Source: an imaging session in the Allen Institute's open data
# Inhibitory cells that notice a patch moving against the crowd

Parvalbumin (PV) interneurons are often described as the volume control of the cortex. They collect excitation from many neighbours and return fast inhibition, so they should report how busy the local circuit is and little about why. In this mouse their activity depended on the pattern of motion. When a small patch of dots moved differently from the dots around it, almost half the PV cells in three visual areas became more active, apparently released from suppression by uniform motion. That signal arrived about 150 ms after the response to the dots themselves, and it roughly doubled when the mouse walked.

In a fourth area, imaged at the same moment, PV cells gave no sign of the patch. They followed the animal's locomotion so closely that the running wheel predicted 78% of the variance in their average activity.

## The circuit and the experiment

PV cells, mostly basket cells, inhibit the cell bodies of nearby pyramidal neurons. Their activity therefore indicates both what the local excitatory network is doing and how much restraint it is about to receive. Here they were recorded in primary visual cortex (V1) and in the anterolateral (AL), posteromedial (PM) and anteromedial (AM) areas. In earlier work, excitatory cells in these three higher areas followed coherent motion more strongly than those in V1 (Sit and Goard, 2020).

An adult male mouse, expressing the calcium indicator GCaMP6s in PV cells, watched a screen for 63 minutes with no task. Each area was imaged at two depths in layer 2/3, between 151 and 261 µm, about 9.5 times a second. There were 66 usable cells: 13 in V1, 21 in AL, 21 in PM and 11 in AM. The mouse walked 44% of the time, typically at a slow 3.6 cm/s.

Bright dots appeared on a dark screen 1,989 times, for one second each, with half-second gaps. They drifted left, right or up. Some trials showed one uniform field. In others a round patch, usually about 20 degrees across at the standard viewing distance, moved opposite or at right angles to its surround. In the rest the patch appeared alone. Successive blocks varied coherence (the share of dots moving together), density, speed and patch size. Twelve minutes of flickering spots ended the session.

Stray screen light appeared in the images within 40 ms of the logged stimulus times, confirming the alignment. A screen of dots activated 58 of the 66 cells. Signals below are percentage changes in fluorescence (ΔF/F), with standard errors, and usually cover 0.4 to 1.2 s after dot onset. They understate changes in dim cells, especially in V1 and AM. For scale, a screen of dots raised the average cell by 3% in the still mouse.

## A discordant patch recruits extra inhibition

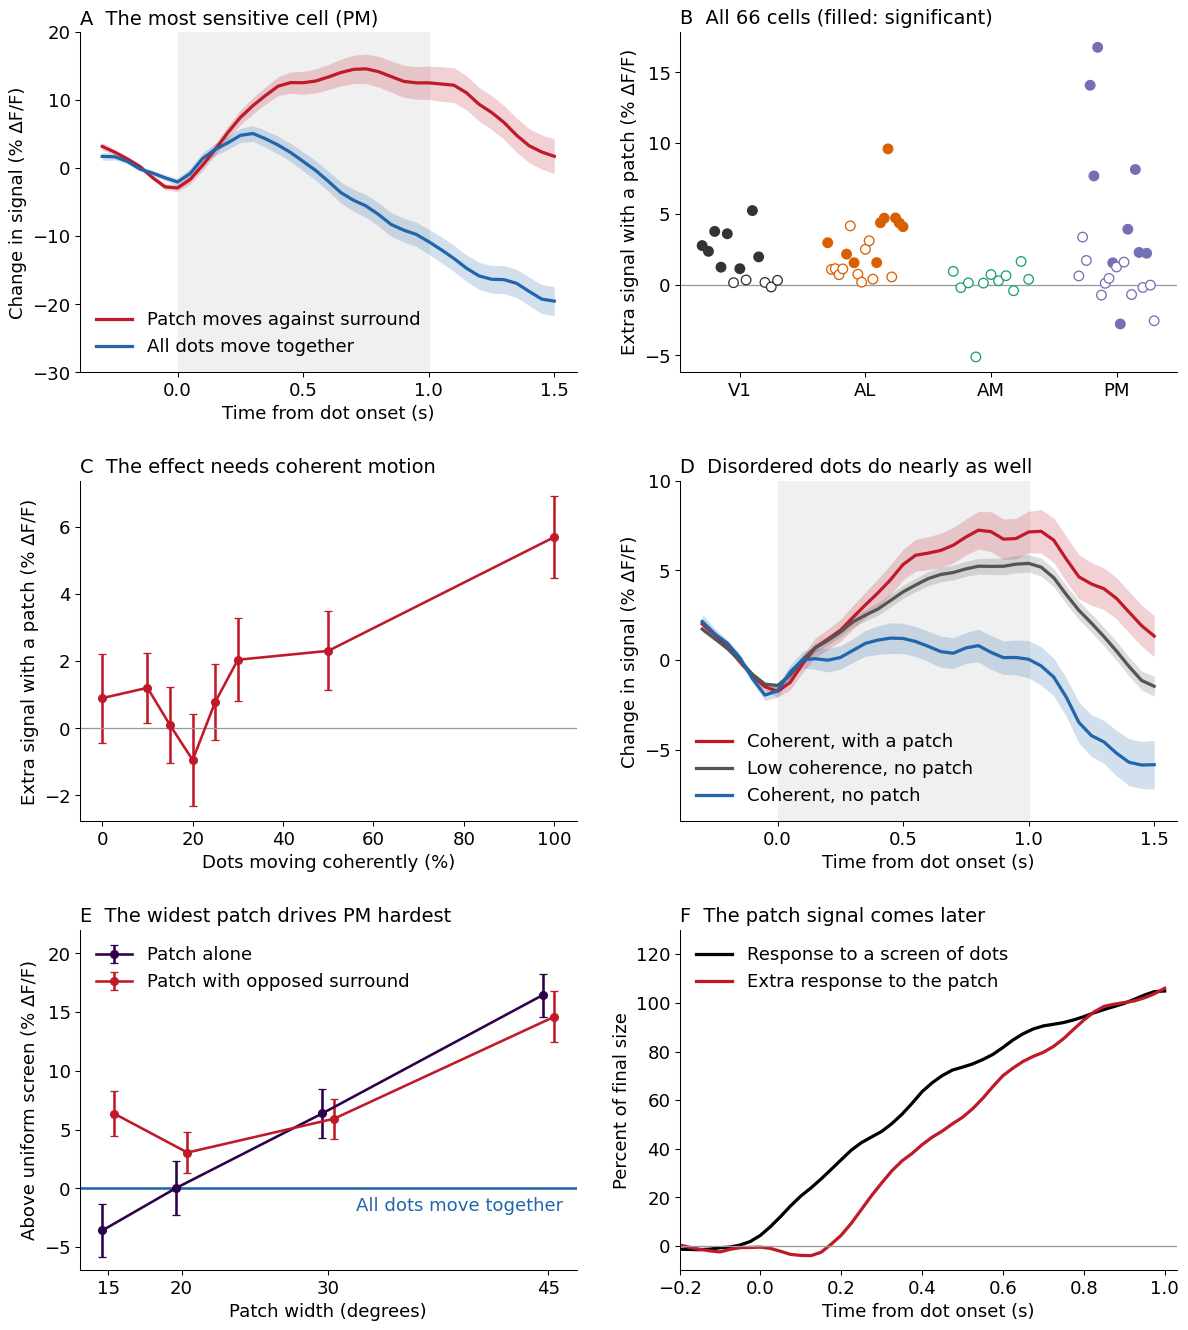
The most sensitive cell, in PM, began every full-screen trial in the same way (panel A). If all the dots moved together, its signal turned downward after 0.3 s and was 11% below its starting level at one second. If a patch moved against the surround, the signal kept climbing and ended 13% above.

Across 780 fully coherent trials, a patch 15 to 20 degrees wide raised activity in 26 cells and lowered it in one (panel B). The boosted cells were 8 of 13 in V1, 10 of 21 in AL, 8 of 21 in PM and none of 11 in AM. The average gain was 1.8 ± 0.3% in V1, 2.6 ± 0.5% in AL, 2.9 ± 0.5% in PM and −0.1 ± 0.5% in AM. Shuffled trials yielded almost no boosted cells. Each cell kept its own sensitivity between earlier and later trials (correlation 0.83 across cells).

The cells were responding to a relation between motions. On trials with horizontal motion only, uniform and opposed displays contain the same local directions equally often, so a cell that merely added centre and surround would show no average difference. AL and PM kept their gain on those trials, at 2.6% and 2.7%. V1 fell to 1.2%, so part of its gain may reflect a simple liking for horizontal motion.

Nor was the seam around the patch enough (panel C). In 23 cells chosen on separate trials, the patch added 5.7 ± 1.1% at full coherence and 2.4% at half coherence. At 30% coherence or less, with the same seam present, it added only 0.6 ± 0.5%.

The patch did not measurably change pupil size or walking. Its effect survived in the third of trials with the least eye movement, at 1.9% against 2.5% overall for the three areas. The tissue around the cells showed the same effect at about a third of the size or less, too little to account for the cells' signals.

## Uniform motion holds the cells down

The cells were not dedicated patch detectors. In the same 23 cells, a screen of low-coherence dots with no patch gave 4.0 ± 0.9% more than uniform motion, most of what the patch gave (panel D).

Patch size exposed the suppression. Alone, a small patch beat the uniform screen in only five cells, and 15 of the 26 boosted cells preferred the full screen. But a lone 45-degree patch beat the uniform screen in 16 cells, ten of them in PM. It left the average PM cell 16 ± 2% more active than a whole screen moving the same way (panel E). Adding an opposed surround barely changed that, at 15 ± 2%. Across V1, AL and PM, this widest patch added 9.8 ± 1.2% in a discordant surround, against 3.7 ± 1.0% for small patches in the same block. The small patch probably covered only part of most receptive fields.

The probable mechanism is surround suppression that depends on direction. On this account, pyramidal cells are damped when their surround moves as their centre does, a discordant patch releases them, and PV cells inherit the release. If so, PV cells are unlikely to be the source of that suppression, because they are least active when it should be strongest. Inhibitory cells in the mouse superior colliculus behave differently: there, excitatory cells are boosted by opposed motion, while inhibitory cells are suppressed by any surround (Barchini et al., 2018).

## The patch signal comes late and grows with walking

The 26 boosted cells first reported that dots had appeared, and only then that some of them disagreed (panel F). Their response to a screen of dots reached a fifth of its final size at 0.10 s. The extra response to the patch reached that point at about 0.25 s. The lag was about 150 ms, with a 95% interval of 100 to 225 ms. The indicator is slow, but both signals passed through it in the same cells.

The delay would fit a comparison made through horizontal connections or feedback. It could also reflect the time needed to extract direction after the flash of dot onset, and this session cannot separate the two.

Walking enlarged the patch signal. Averaged over all cells in V1, AL and PM, it was 1.6 ± 0.5% in the still mouse and 3.9 ± 0.6% during walking. The fastest dots, which gave a larger patch signal, came mostly during walking, but at the standard speed the values were still 1.7% and 3.4%. Some of that increase could be a general rise in responsiveness, or the indicator's greater sensitivity in already active cells.

## In AM, inhibition follows locomotion

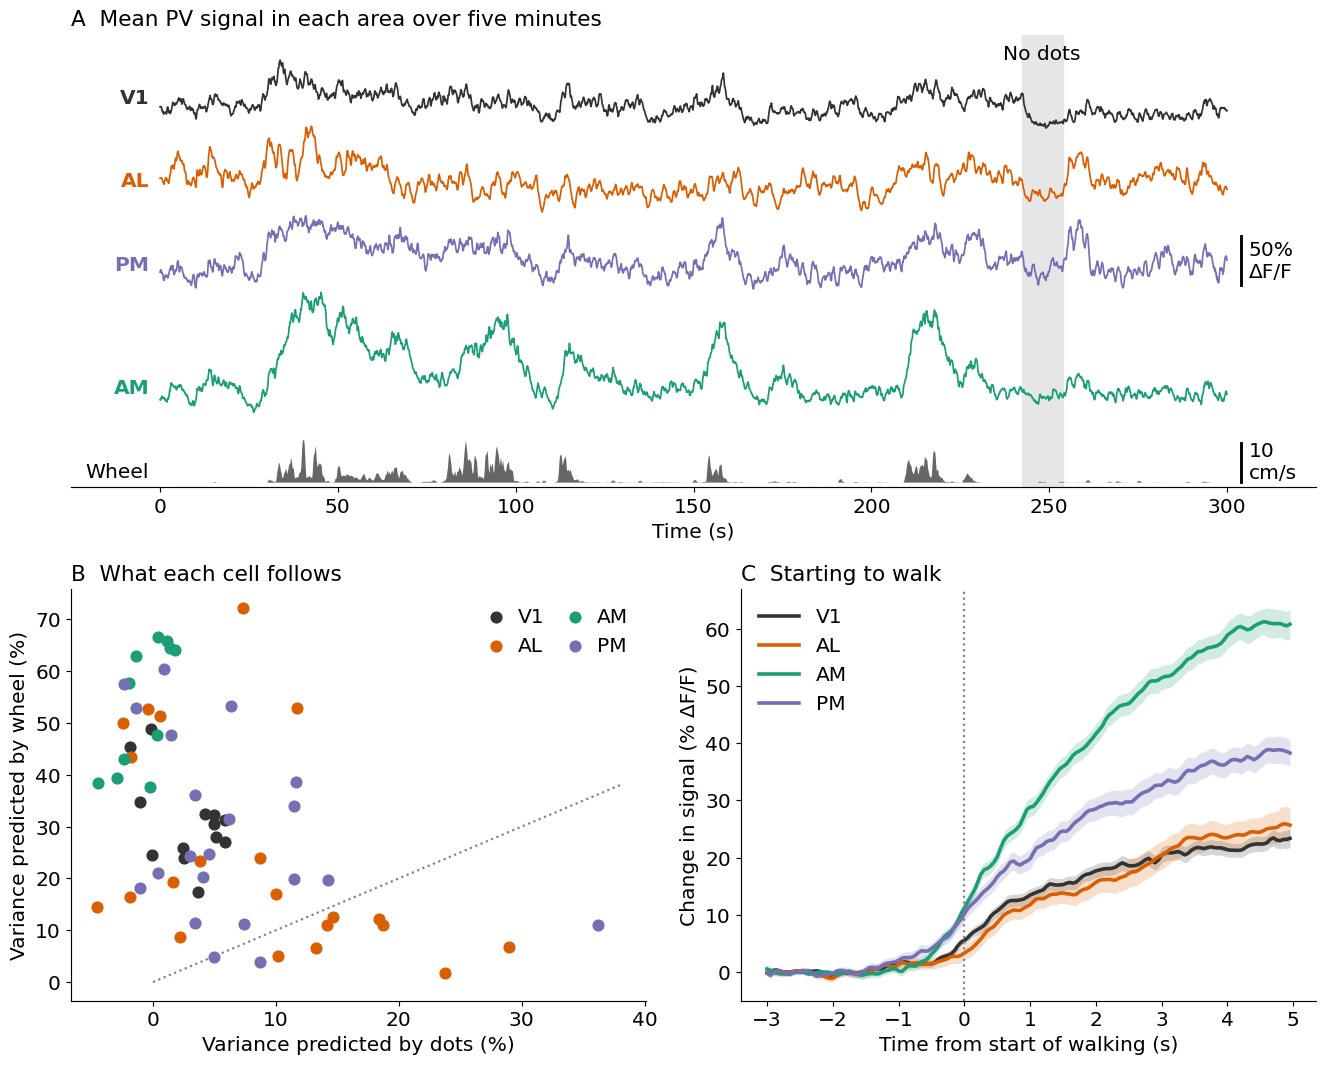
Walking raised activity in 57 of the 66 cells and significantly lowered it in none. The median rise was 33% in AM, 22% in AL, 19% in PM and 7% in V1. V1's low value reflects its dim cells: measured against their own brightness above the background, V1 cells rose about 40%, like those in PM, and AM cells nearly doubled. AM cells rose and fell with the bouts of walking and were nearly flat in between (panel A).

On held-out stretches of the recording, the wheel predicted 58% of the variance of the median AM cell, and the dots predicted essentially none (panel B). The wheel predicted about 30% in V1, 24% in PM and 16% in AL, while the dots predicted 4 to 9%. AL was the most mixed area. Eight of its 21 cells followed the dots better than the wheel, yet it also held the most wheel-bound cell of all. Only three cells elsewhere, all in PM, favoured the dots.

The cells began to rise around the mouse's first movements (panel C). Over 58 starts from rest, V1, PM and AM reached a tenth of their eventual rise 0.35 to 0.6 s before walking was under way. But the wheel often twitched first. Measured from that twitch, the lead was only 0.1 to 0.3 s, and it all but vanished when starts after shorter rests were included. The pupil followed 0.3 s after the start. Brain movement is an unlikely cause of a rise that builds over seconds and has the same sign in nearly every cell. Each cell also kept its walking response under the flickering spots (correlation 0.89 across cells).

PV cells in V1 are known to respond to locomotion, even in darkness (Pakan et al., 2016). With a grey screen, Dipoppa et al. (2018) found mixed effects at these depths, but locomotion generally enlarged the cells' visual responses. The near-constant stimulation here may explain the uniform sign. The drive could be motor-related, neuromodulatory or sensory feedback from the body. AM borders parietal cortex and may receive more of it. Its weak visual responses could equally mean that this one field of view faced a poorly stimulated part of visual space.

In 18 long bouts, the walking signal faded by 27% between its early peak and the period after 20 s. This looks like adaptation, but the mouse slowed slightly, and cells indifferent to walking dimmed too. Blood vessels are known to alter two-photon signals during locomotion (Yogesh et al., 2025), so the fade may not be neural.

## PV cells care about direction and speed, and coherence can quiet them

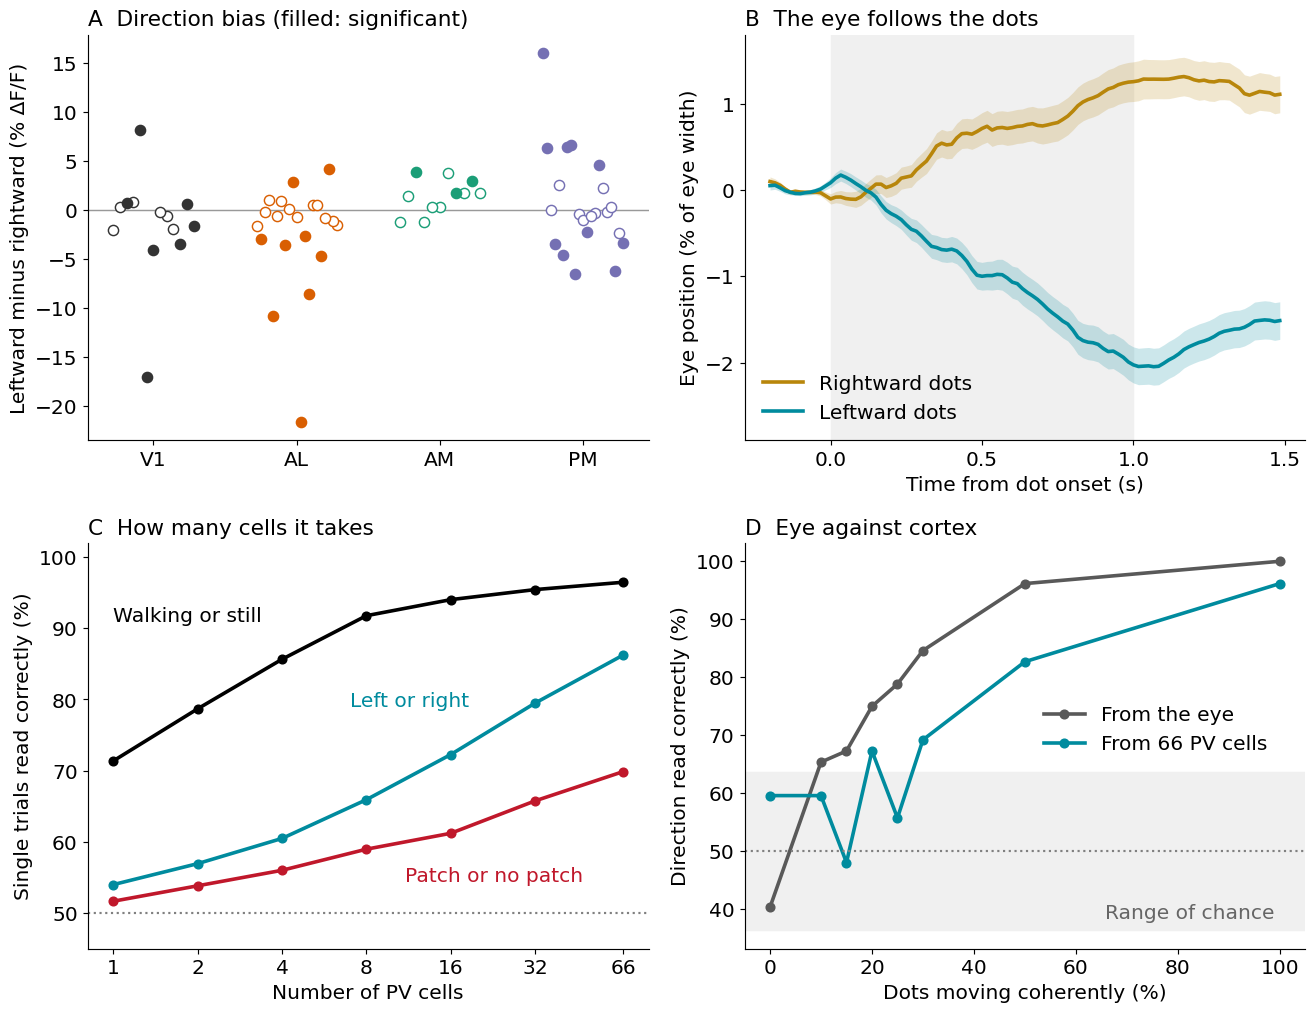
Thirty cells distinguished leftward from rightward motion, 13 preferring left and 17 right (panel A). Most biases were a few percent, but the largest in V1, AL and PM were 16 to 22%. They held between earlier and later trials (correlation 0.84). PV cells with opposite preferences shared the same field of view, which suggests that each draws on its own sample of excitatory inputs.

Other preferences were shared. Thirty-five cells responded more to horizontal than to upward motion, and three did the reverse. Doubling the speed from roughly 18 to 37 degrees per second raised activity in 34 cells and lowered it in one. AL gained most, 8.1%, though only half as much without a patch. The step from 4 to 18 degrees per second made no average difference.

Making the dots move together did not generally recruit more inhibition. In V1, 8 of 13 cells became less active as coherence rose and none became more active, an average loss of 2.2 ± 0.5%. Most of that loss came from upward motion. In AL, six cells rose and seven fell.

Besides surround suppression, pooling may contribute. Incoherent dots contain every direction and excite many pyramidal cells a little. Coherent dots excite one group strongly and abandon the rest. A PV cell then gains only if that group is well represented among its inputs, and upward motion may have been poorly represented here.

## One direction moves both AM and the mouse

AM was not blind. Late in the trial, from 0.8 to 1.5 s, its cells were 5.0 ± 0.9% more active after leftward than after rightward motion. Seven of 11 showed this bias and none the reverse, although one cell, at 21%, lifted the average. AL leaned the other way.

Leftward motion also affected the animal. Compared with rightward motion, it left the pupil 4% wider, and a mouse that was already walking went 1.9 ± 0.8 cm/s faster. In cells so tied to locomotion, that could pass for visual tuning. Allowing for walking and pupil size did roughly halve the AM bias, to 2.7 ± 0.8%. Yet a bias of 3.4 ± 0.8% remained on trials when the wheel stayed still.

Part of AM's preference therefore seems to reflect the animal's reaction. The rest may be visual, or may reflect movements the wheel missed. With the screen in its usual place beside the right eye, leftward dots travel from back to front, against the flow that forward walking produces. One guess is that this flow prompts the mouse to correct its position, and that AM registers both the flow and the correction.

## A few cells report walking, but the eye reports direction better than all 66

Walking could be read from very few cells (panel C). One randomly chosen cell told walking from stillness on 71% of held-out trials, and one AM cell did so on 85%. Eight random cells reached 92%. Direction was spread much more thinly. One cell told left from right on 54% of trials, 16 cells on 72% and all 66 on 86%. The whole population detected the patch on 70% of trials, and AM alone was at chance.

Meanwhile the eye followed the dots (panel B), drifting about 1.6 times as fast for leftward as for rightward motion. This is the optokinetic reflex, which steadies the image on the retina. The slow drift between quick resets gave the direction on 96% of fully coherent trials. In the block that varied coherence (panel D), with only 10 to 30% of dots moving together, the eye was still right on 74% of trials, against 60% for the PV cells.

Speed separated the two most sharply. For the fastest dots the eye scored 100% and the cells 96%. For the slowest, about 4 degrees per second, the eye scored 90% and the cells fell to 54%, no better than chance. The cells did not appear simply to echo the eye: on the 20 trials where the eye gave the wrong answer, they gave the right one 18 times.

The reflex is known to draw on retinal cells specialised for slow, wide-field motion, which project directly to the brainstem. That pathway probably explains how the mouse tracked motion that these interneurons barely distinguished. Their spikes, or the unrecorded pyramidal cells, may well have carried more.

## A wide pupil need not mean more inhibition

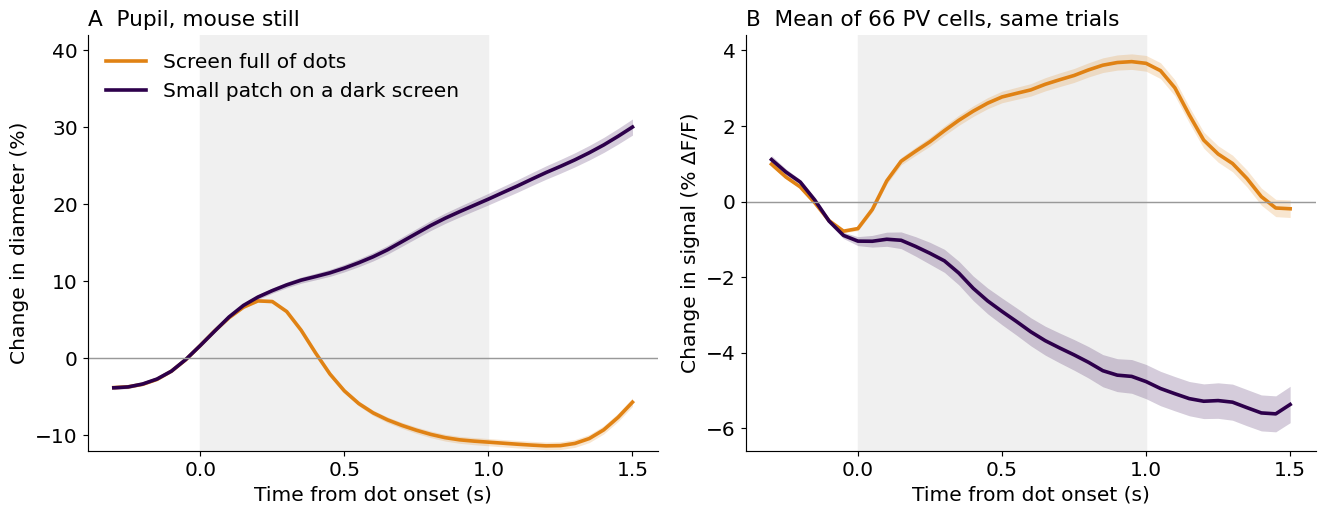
Under the flickering spots, pupil size and PV activity rose and fell together, with correlations of 0.60 to 0.74 in the four areas. Most of that came with walking: at rest the correlations were 0.25 or less.

The dots pulled the two apart through the pupil's light reflex. In the still mouse, a full screen narrowed the pupil 9% by the trial's end, while PV activity rose by 3%. A lone patch left the screen mostly dark, and the pupil widened by 28% while PV activity fell by 4%, probably the decay of earlier responses. During two longer dark pauses with the mouse at rest, the pupil roughly doubled in diameter while activity dipped in all four areas. Even under the spots, the pupil predicted only 20% of the median cell's variance and the wheel 40%.

With the direct effect of light set aside, a smaller pupil in the resting mouse went with more PV activity in V1 and AL (correlations −0.31 and −0.44). AM and PM showed no such relation. This might reflect stronger responses to dot onset in a drowsy cortex, but it did not recur under the flickering spots and remains tentative. The firmer conclusion is that movement, more than pupil size, marks the state that drives these cells.

## What this adds up to

In this mouse, PV activity had two main parts. A large, slow part came with locomotion and reached all four areas, most completely AM. A smaller, faster part reflected the scene in V1, AL and PM, where many cells were held down by uniform motion and released when part of it disagreed. The two interacted, so that a discordant patch recruited the most inhibition while the mouse walked. A plausible function is to keep inhibition in step with excitation when an object stands out from a moving background.

These are observations from one animal, with one location per area and sparse labelling that may favour active cells. Receptive fields could not be mapped, so differences between areas may partly be differences in where the cells were looking. Calcium signals also give only an indirect measure of the inhibition that pyramidal cells actually received.

